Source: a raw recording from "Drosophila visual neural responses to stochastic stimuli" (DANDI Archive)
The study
The authors image neurons of the motion-detection circuit in the optic lobe of living fruit flies by two-photon microscopy during visual stimulation. They alter ion channel expression in single cell types to ask how the timing of excitatory and inhibitory inputs relates to the speed tuning of the direction-selective T4 (light edges) and T5 (dark edges) cells.

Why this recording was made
Going by its label, it is a genetic control, a female carrying the cac (cacophony calcium channel) RNAi transgene with no target cell type, for comparison with flies such as those with the RNAi in CT1. T4 and T5 express GCaMP6f, which brightens as calcium rises. Left: fluorescence at fixed contrast. Right: dF/F against each pixel's 25th percentile in the clip, black -44.1% to white +595.4%, dim pixels damped. The clip is the first 59.69 s (780 of 12762 raw frames, 4 averaged per frame, 195 frames; 13 Hz assumed, though the series header says 3 Hz). The session included isolated bars, but what was shown in this clip and when is not stored. Scale and orientation are unknown. Frames appear already motion-corrected, which can leave black margins and jumps; bleaching is uncorrected. Stripes or uniform flicker are probably stray stimulus light. The clip was not chosen for its content and may be uneventful.

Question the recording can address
Does T4/T5 calcium signal change during the clip, and if so where, when and how strongly?

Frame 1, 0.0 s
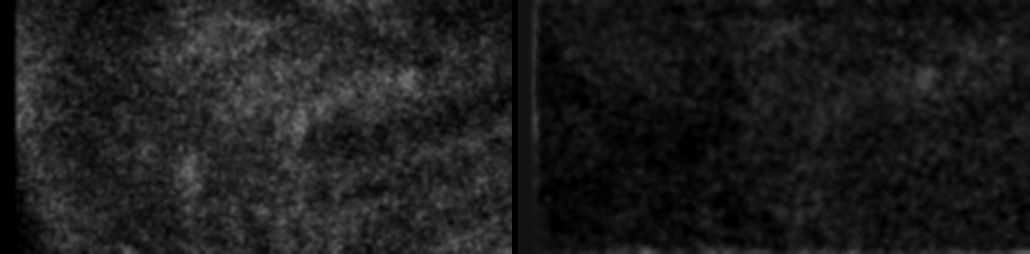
T4 and T5 are the fly's first strongly direction-selective neurons, and this plane cuts through their GCaMP6f-filled processes in the optic lobe. From other work, T4 dendrites in the medulla collect light-edge signals and T5 dendrites in the lobula collect dark-edge signals. Each cell compares excitatory and inhibitory inputs from neighbouring points in visual space, and their relative timing helps set preferred direction and speed. Axons of both types end in four lobula plate layers, sorted by direction. CT1 is one inhibitory input to both. Cacophony is the main presynaptic voltage-gated calcium channel, so its knockdown in an input neuron could alter transmitter release. Here the RNAi has no target cell type, so the circuit should work normally, giving a reference for the knockdown flies.

At this moment most of the population appears near resting calcium: the processes form a dim, diffuse neuropil with faint bands, and dF/F is low almost everywhere. A few compact patches stand out in fluorescence, but only one is clearly, though weakly, raised in dF/F. It may be a modestly active terminal or cluster; the others are probably denser or better-labelled processes. The frame alone cannot identify the layer, separate T4 from T5, or show whether a stimulus is present.

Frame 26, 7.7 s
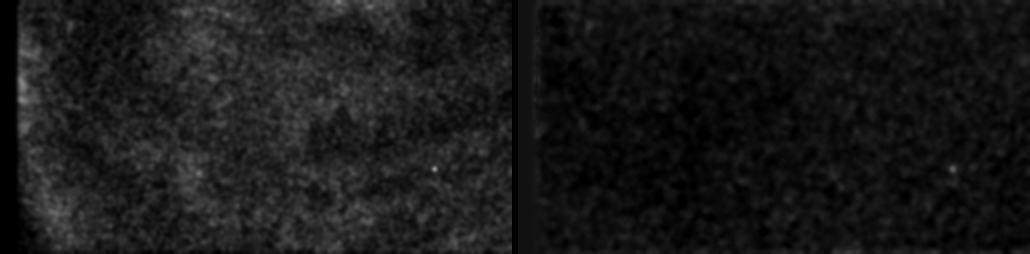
T4 and T5 stay near resting calcium, with no population-wide or travelling response over these 7.7 s. The patch that was weakly raised at the start has largely faded by about 1.2 s. That is compatible with GCaMP6f decay after a brief response in one terminal or cluster, but the patch could also have slipped out of the plane: other fluorescent patches and the curved rim of neuropil change together, with almost no matching dF/F. A second small, rounded patch rises faintly near 3.7 s and is gone by 5.2 s, so it is at most an isolated, weak transient.

The pinpoint now visible is smaller than those patches and was absent about a second earlier, so it is more likely detector noise than a calcium event. The slight overall dimming could reflect bleaching, a focus shift or calcium settling. Quiet cells would fit a period without effective motion, since T4 and T5 respond weakly to unchanging scenes in other work, but the stimulus here is unknown.

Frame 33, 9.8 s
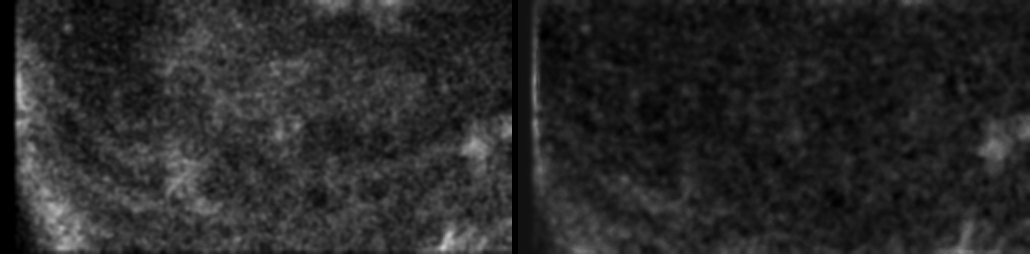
Some T4/T5 processes on the far side of the field brighten together between about 8.6 and 9.8 s, most likely because their calcium rises. A patch at the lower margin of the neuropil appears by 8.6 s. By 9.2 s it is stronger and a second patch has appeared nearby, higher up; this one exceeds 200% dF/F at 9.5–9.8 s. Compact, neighbouring signals lasting about a second suit GCaMP6f in a few processes receiving effective local drive, and in several other flies of this dataset activity also rises at about 8–10 s, which points to a stimulus.

The curved rim and the faint arcs inside it brighten over the same second, but the landmarks beside them do not move measurably, so a depth shift is a weaker explanation. Part of the rise is not local: even the darkest tissue lifts from 8.6 s, as stray stimulus light or out-of-focus fluorescence would do. Only signals well above that even lift count as calcium in particular processes. The rim's recovery argues against bleaching as the sole cause of the earlier dimming, and the pinpoint's loss by 8.0 s supports noise.

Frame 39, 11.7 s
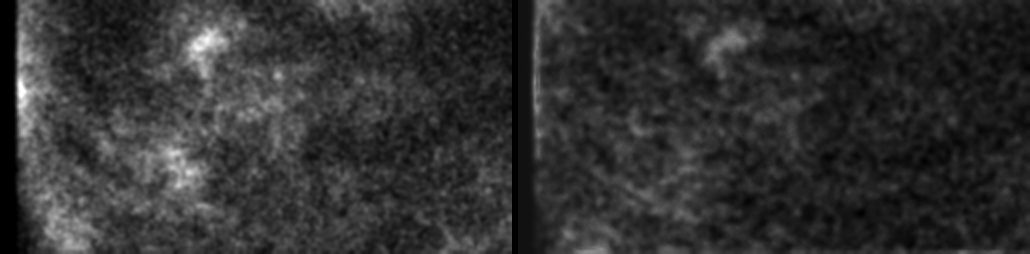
Different groups of T4/T5 processes become active in turn, as local calcium signals would. The upper of the two far patches falls from about 130% dF/F at 10.2 s to under 40% by 10.8 s, while its neighbour at the lower margin fades more slowly. Meanwhile a broader, diffuse patch in the central neuropil rises from about 9.8 s, peaks near 140% at 11.1 s and weakens by 11.7 s. A small process nearer the rim flickers up at 11.4 s, and a compact patch with a short tail in the upper central neuropil then jumps to about 150% within 0.3 s, in fluorescence and dF/F alike.

A depth shift explains this poorly, because patches fade in one place as others rise elsewhere while the rim stays bright and the landmarks move by well under 1% of the field width. Because T4/T5 arrays are retinotopic, the order, from far to near the rim, could reflect an edge crossing the visual field or separate bars at different positions. The sites are too scattered to distinguish these, and spontaneous activity remains possible from this fly alone.

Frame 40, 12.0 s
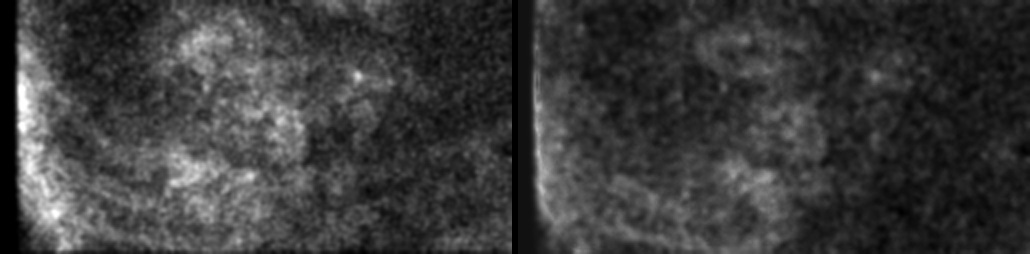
Calcium now rises in many T4/T5 processes at once, from the upper central group down through the central neuropil, and along much of the rim. Within one 0.3 s step the lower central processes reach nearly 300% dF/F and the central patch doubles to about 160%, while the compact upper patch of 11.7 s dims slightly and opens into a faint, ring-like outline. GCaMP6f can rise this quickly, and new texture appears because processes that were silent become visible, so a changed pattern need not mean a changed plane.

The tissue does move a little: landmarks shift by about 1% of the field height. That, or a small accompanying depth change, may sharpen the fine curved processes beside the rim. But the strong gains sit in particular patches, whereas an even lift would raise the whole field, so movement is unlikely to be the main cause. The leading signal is displaced from the upper central group toward the lower neuropil, as if the next part of a retinotopic array were being recruited.

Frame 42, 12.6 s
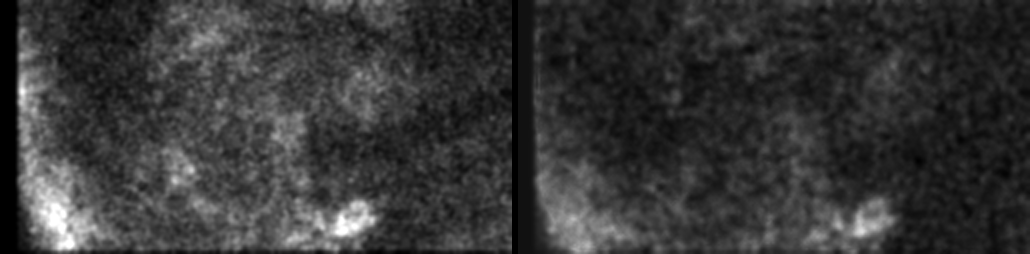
The active group of T4/T5 processes moves on through the neuropil, as a retinotopic array crossed by a moving edge or bar would do. From the upper and central neuropil at 12.0 s, the leading signal passes to the lower central neuropil at 12.3 s, including a rounded, dim-centred patch, and by 12.6 s to a compact patch at the lower margin, farther from the rim. Tissue there was raised by about 65% 0.3 s earlier and is now at about 300% dF/F. The patches behind it fall as it rises, in keeping with brief calcium entry and GCaMP6f decay.

The rim follows its own sequence: its middle and lower parts are bright at 12.0 s, then the signal concentrates in the lower rim at 12.3 s and begins to decline at 12.6 s. Landmarks remain displaced by only about 1% of the field height, so a little movement accompanies the sequence but cannot carry a signal this far. The rim probably belongs to another layer or neuropil of the same motion pathway, though its identity is unknown.

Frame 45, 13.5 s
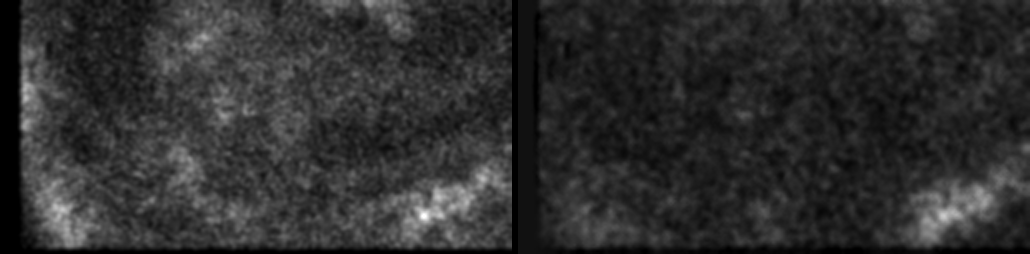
T4/T5 processes along the lower margin of the neuropil become active one after another, in a wave moving away from the curved rim. The patch seen at 12.6 s extends ahead by 12.9 s, its centre moves on by 13.2 s, and by 13.5 s the signal is a longer, more diffuse band reaching the far side of the field. The wave covers about a quarter of the field width per second. The processes it started in fall from about 300% dF/F to near the surrounding level within 0.9 s, in keeping with GCaMP6f's fast decay.

The landmarks in the central neuropil have returned to their resting positions, and no tissue slides along with the signal, so movement cannot explain it. A retinotopic array swept by a moving edge or bar would behave this way, with the band probably following one layer of processes. Five other flies in this dataset show a similar sweep at about 12–14 s, which makes a shared visual stimulus much more likely than spontaneous activity, although the stimulus itself is not recorded here. The lower rim dims over the same interval, as decaying calcium would.

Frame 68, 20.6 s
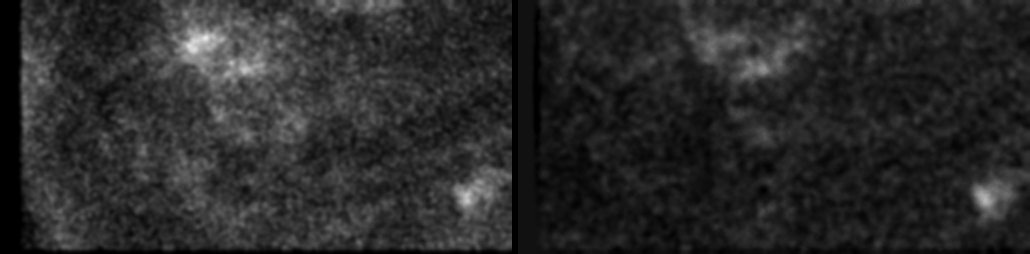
One cluster of T4/T5 processes at the far end of the lower margin holds a sustained calcium signal after the wave arrives there. The band peaks as a compact far patch at 13.8 s, drops to less than half by 14.5 s as a transient should, then recovers and stays at roughly 200–260% dF/F to 20.6 s. A single GCaMP6f transient would have been over, so calcium entry is probably continuing or repeating where the wave ended; a bright structure resting in the plane is less likely, since landmarks move by less than 1% of the field.

In the central neuropil, a small curved process brightens around 14.8–16.0 s and fades. A broader group farther up rises from 17.2 s, peaks near 18.2 s, weakens by 19.4 s and recovers by 20.6 s with its neighbour. This waxing and waning at fixed positions suits local, perhaps repeated, calcium responses. The even lift that began at 8.6 s also persists, so the modest dF/F spread over the rest of the field, some 30–40%, is probably stray light or out-of-focus fluorescence rather than activity everywhere.

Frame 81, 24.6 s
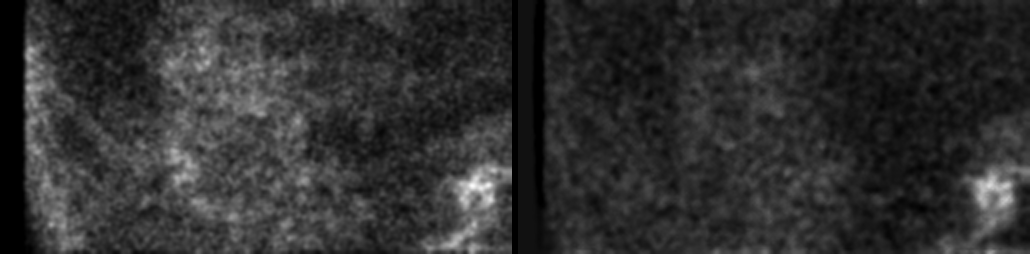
The far T4/T5 cluster stays bright and recruits more processes, while the upper central group loses its signal. From about 21.8 s the far cluster gains a dimmer branch on one side, and from 22.8 s a tail toward the lower margin. By 24.0 s it is a star-shaped arbor with a dim centre, at more than 300% dF/F. More than ten seconds without decay requires ongoing or repeated calcium entry, or a bright structure held in the plane; the steady growth of the signal favours activity.

The upper central group dips near 22.2 s, recovers with finely resolved processes at 22.8–23.4 s, then drops from about 150% to 55% between 23.7 and 24.6 s, leaving diffuse texture. That is slow enough for calcium clearance and GCaMP6f decay. The rim sharpens and thin processes appear inside it over the same second, and landmarks return by about 1% of the field height, so a small change of plane may contribute as well. Waxing and waning in this group are therefore better read as calcium changes with some movement added than as focus changes alone.

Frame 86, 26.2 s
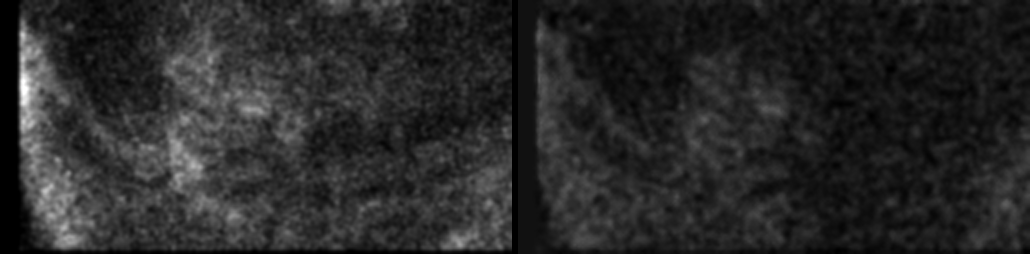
A second wave of T4/T5 activity runs along the lower margin away from the rim, and the far cluster loses its long-held signal as the wave reaches it. At 24.9 s compact spots appear along the lower margin, on nearly the same site as the patch of 12.6 s; by 25.2 s they have become a curved process reaching toward the cluster, and by 25.5 s this has merged into a broader loop. The start site falls from about 160% dF/F to 35% by 25.5 s. Direction, path and speed resemble the 12.6–13.5 s wave about 12 s earlier, with roughly half the strength. Four of five other flies also show a sweep at about 24–26 s.

The cluster opens into a ragged ring by 24.9 s, stays near 180% through 25.8 s, then falls to about 60% at 26.2 s, fast but within the range of decay seen at other sites. The rim and its inner arcs brighten, yet landmarks keep their positions, so movement is not the main cause. Whatever kept calcium high in the cluster probably ended with this second stimulus pass.

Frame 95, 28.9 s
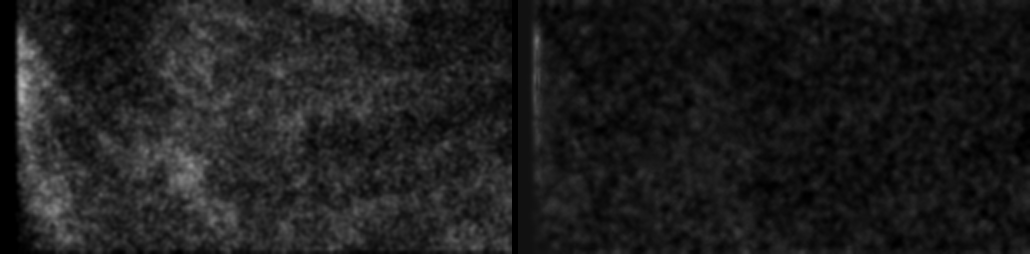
T4 and T5 return to a quiet, near-resting state, with no new local response. The upper central group and its small neighbouring patch are modestly raised at 26.5 s, weaken by 27.1 s and are nearly lost in dF/F by 28.0 s. The rim dims more gradually, and by 28.9 s dF/F is low throughout the neuropil.

A fade over about 1.5 s suits calcium clearance and GCaMP6f decay after the second wave. The even lift present since about 9 s also disappears between 24.6 and 27.7 s, in the darkest tissue as much as elsewhere, so part of the general dimming is probably stray light or out-of-focus fluorescence falling away. Landmarks stay within about 1 part in 200 of the field width, so the plane is close to the one seen at rest before 8 s. The compact lower central patch remains visible with low dF/F, so it is probably densely labelled rather than active. The far cluster does not reappear, as expected if its earlier signal was calcium that has now cleared.

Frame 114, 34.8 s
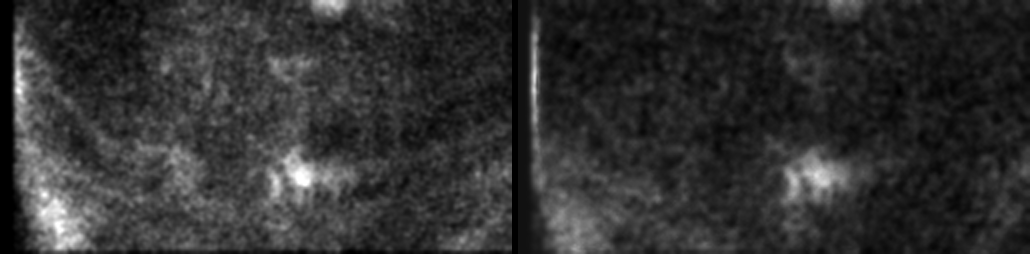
T4/T5 processes become active in a clear wave that moves toward the rim, opposite to the waves at 12.6 and 24.9 s. dF/F stays near its floor through 32.9 s. At 33.2 s a patch lights up at the far margin, by 33.8 s it is an oblique, beaded band, at 34.2–34.5 s the band lies closer to the neuropil's centre, and by 34.8 s a compact, branched cluster nearer the rim is bright. The signal passes each site at 300% dF/F or more for only two or three steps and travels about a fifth of the field width per second. The densely labelled landmarks do not move, so the signal crosses stationary tissue.

This band runs parallel to the lower-margin band, about a tenth of the field width away from it. A site midway along it rises to about 325% now but stayed below 50% in the 12–14 s wave; a lower-margin site that reached 300% then reaches only about 70%. In other work, T4/T5 axons of opposite preferred direction end in neighbouring lobula plate layers (PMC5582866), and two such layers would probably look like this. The other five flies also show a reversed sweep at about 33–36 s, so a stimulus moving the other way is the likely cause. The lower rim begins to brighten at 34.8 s.

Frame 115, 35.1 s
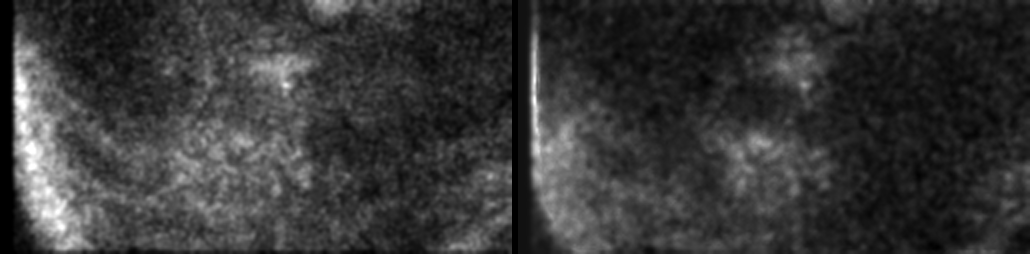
The wave of T4/T5 activity continues toward the rim, and the branched cluster it has passed decays. Within one step the cluster falls from about 355% dF/F to 120%, a drop close to the steepest seen at sites along the band a moment earlier, while diffuse signal appears in the central neuropil nearer the rim. GCaMP6f can fall this fast once calcium entry stops, so no change of plane is needed.

The upper central group begins to light up on its far side, with a T-shaped outline, and the rim signal moves up from its lower part at 34.8 s to its middle. At 12.0–12.6 s the rim signal instead went from the middle to the lower part and the neuropil from upper centre to lower margin, so both are now running in reverse, as expected for motion in the opposite direction. Landmarks shift by less than 1% of the field, so slight movement accompanies the response. The broad, diffuse form of the central signal suggests more overlapping processes here than in the compact band.

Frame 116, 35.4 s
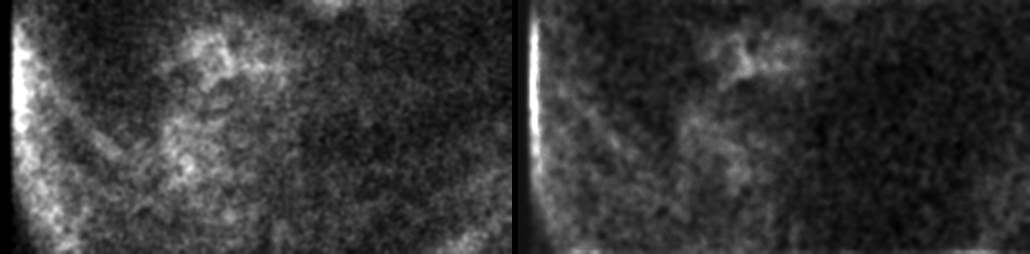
The T4/T5 wave now passes through the upper central group, again from its far side toward the rim. Its far tip peaked at 35.1 s; by 35.4 s the middle of the group is at about 200–235% dF/F and its rim-facing side has jumped from near baseline to over 100%, forming a branched arbor joined to the remains of the T-shaped outline. The diffuse central signal thins at the same time. Calcium entering successive neighbouring processes would give this order, and it prolongs the far-to-near sequence that began at 33.2 s.

The rim signal has spread upward and is now nearly even along its length, with its upper part still rising. Some movement is present: landmarks move by up to about 1% of the field height, and the rim narrows against the image edge, where the strong dF/F line should not be read as calcium. This cannot carry the signal across a third of the field, so the stimulus-driven sequence remains the better explanation.

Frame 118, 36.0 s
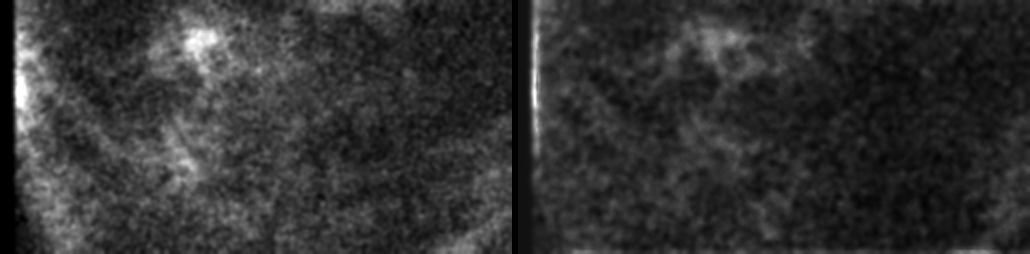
The T4/T5 wave reaches its end in the rim-facing part of the upper central group, which responds strongly. This compact patch was at baseline at 34.8 s, exceeds 100% dF/F at 35.4 s and peaks near 300% at 35.7 s, bright in fluorescence as well. It is therefore a real rise in those processes, not a densely labelled landmark coming back into view.

By 36.0 s the patch has kept its position and outline but dimmed to about 225%, as calcium clearance and GCaMP6f decay would give, while the branched arbor behind it weakens. The upper rim peaks with the patch at 35.7 s and then declines too, ending the rim's lower-to-upper sequence. The same region held the compact patch of 11.7 s at the start of the outward wave, so the two waves run over much the same range of the array in opposite directions. The lower central patch remains visible with lower dF/F, again suggesting dense labelling.

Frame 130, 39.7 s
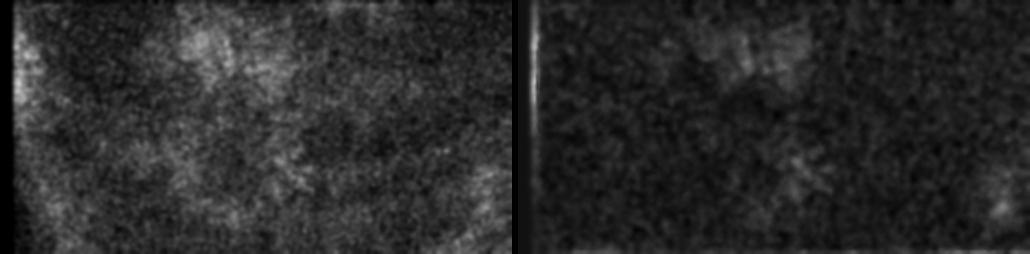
The upper central T4/T5 group, where the last wave ended, keeps a sustained calcium signal, while two weaker groups appear elsewhere. The group's rim-facing part still has about 140–150% dF/F at 37.5–39.1 s, far beyond the life of one GCaMP6f transient, so calcium entry is probably continuing or repeating there. The far cluster did the same after the 13.8 s arrival. It fluctuates, dimming by 37.2 s, recovering around a dim centre by 38.5 s, then losing its compact core as its far-side neighbour becomes relatively stronger.

A branched process in the lower central neuropil appears by about 39.1 s and remains at 39.7 s with modestly raised dF/F. A stronger patch then appears at the far margin by 39.7 s. The rim does not brighten with them, so these are probably small local responses, though their order does not establish a moving stimulus. Landmarks drift by less than 1% of the field, enough to soften the lower central patch and inner strand. An even lift like that of 9–25 s is back, adding perhaps 30% dF/F to the whole field without meaning that all cells are active.

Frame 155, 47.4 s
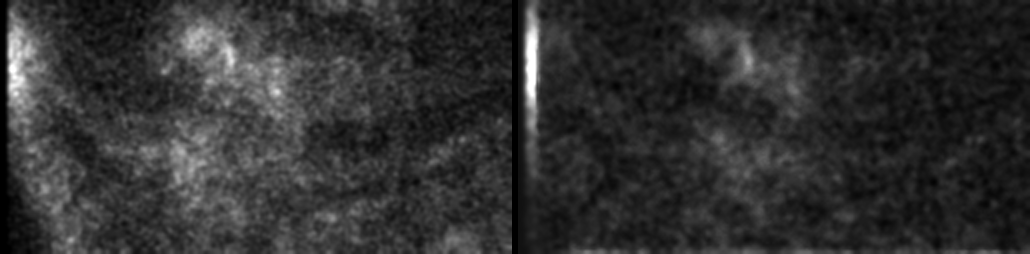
A second wave toward the rim crosses the T4/T5 array, along the same band as at 33.2–34.8 s. It appears at the far margin at 45.5 s with diffuse signal beneath it, is a band at 46.2 s, lies midway at 46.5 s and nearer the rim at 47.1 s, and reaches the upper central group at 47.4 s. The midway site peaks at about 200% dF/F, against 325% in the previous wave, and each site falls within about half a second. The pattern repeats the earlier one with a delay of 12.3 s on the assumed clock. Landmarks shift by about 0.5% of the field and the rim brightens only at the end, so tissue movement is an unlikely cause.

Four of five other flies also show a sweep toward the same side at about 46–48 s, so a repeated stimulus is much more likely than regular movement. The two groups from 39.7 s fade first. A curved upper central process stays raised from 40.9 s, near 120–150%, favouring sustained calcium; the compact part of the same group falls to near baseline at 46.8 s and rises again to about 130% as the wave arrives.

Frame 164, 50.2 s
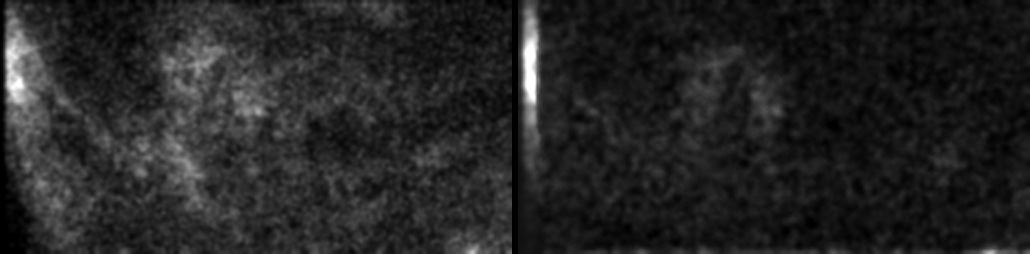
T4 and T5 mostly settle toward rest after the second wave toward the rim, with only weak signals left. The curved upper central process, raised since 40.9 s, peaks again at about 200% dF/F at 47.4–47.7 s and loses its sharp outline by 48.0 s, while its far-side neighbour forms a compact, dim-centred patch at 48.3 s. Both then fade to a faint arch by 50.2 s.

Calcium clearance and GCaMP6f decay suit this gradual fading, and the brief handover could mean neighbouring processes were driven in turn. Landmarks stay within about half a percent of the field, so drift plays little part, though the inner strand sharpens by 50.2 s. The even lift present since about 36 s falls away between 48 and 49 s, which helps remove the diffuse dF/F nearer the rim; that part is probably stray light or out-of-focus fluorescence. The lower central patch stays visible with low dF/F, again suggesting dense labelling.

A small far-side process rises weakly at about 48.3–49.8 s and then fades, making it at most a minor local transient. The bright spot at the lower margin lies against the image edge, where motion correction makes it unreliable.

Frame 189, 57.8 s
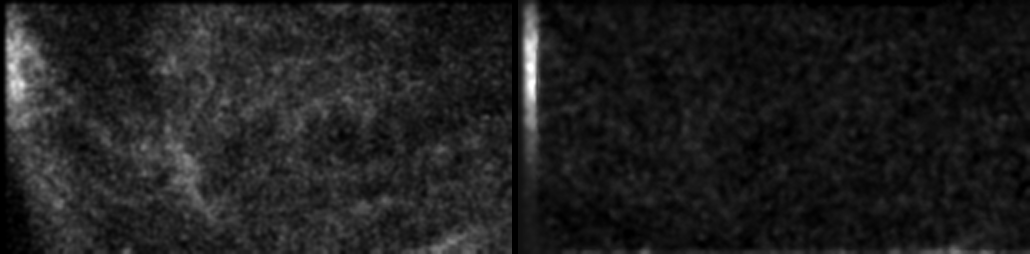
T4 and T5 complete their return to rest, and no new local response is secure over these 7.6 s. The two upper central groups lose their remaining dF/F by about 52.6 s and blend into diffuse neuropil by 54.2 s; afterward dF/F stays near its floor almost everywhere.

The lower central patch and the upper rim keep their places, and the resting pattern closely resembles that of the earlier quiet periods, so declining calcium is better supported than a change of plane. Two to four seconds is long for GCaMP6f decay alone, so activity probably wound down gradually, with the last of the even lift adding to the fade until about 51–52 s. The lower central patch's persistence at low dF/F again fits dense labelling.

A far process along the lower margin is faintly visible by 57.8 s, but its weak dF/F and position at the image edge make it unreliable. This rest follows the pair of waves at 33.2–35.7 and 45.5–47.4 s, just as the rest at 28–33 s followed the pair at 11.7–13.8 and 24.6–25.8 s. Two waves one way, a pause, then two waves the other way suit a programmed stimulus.

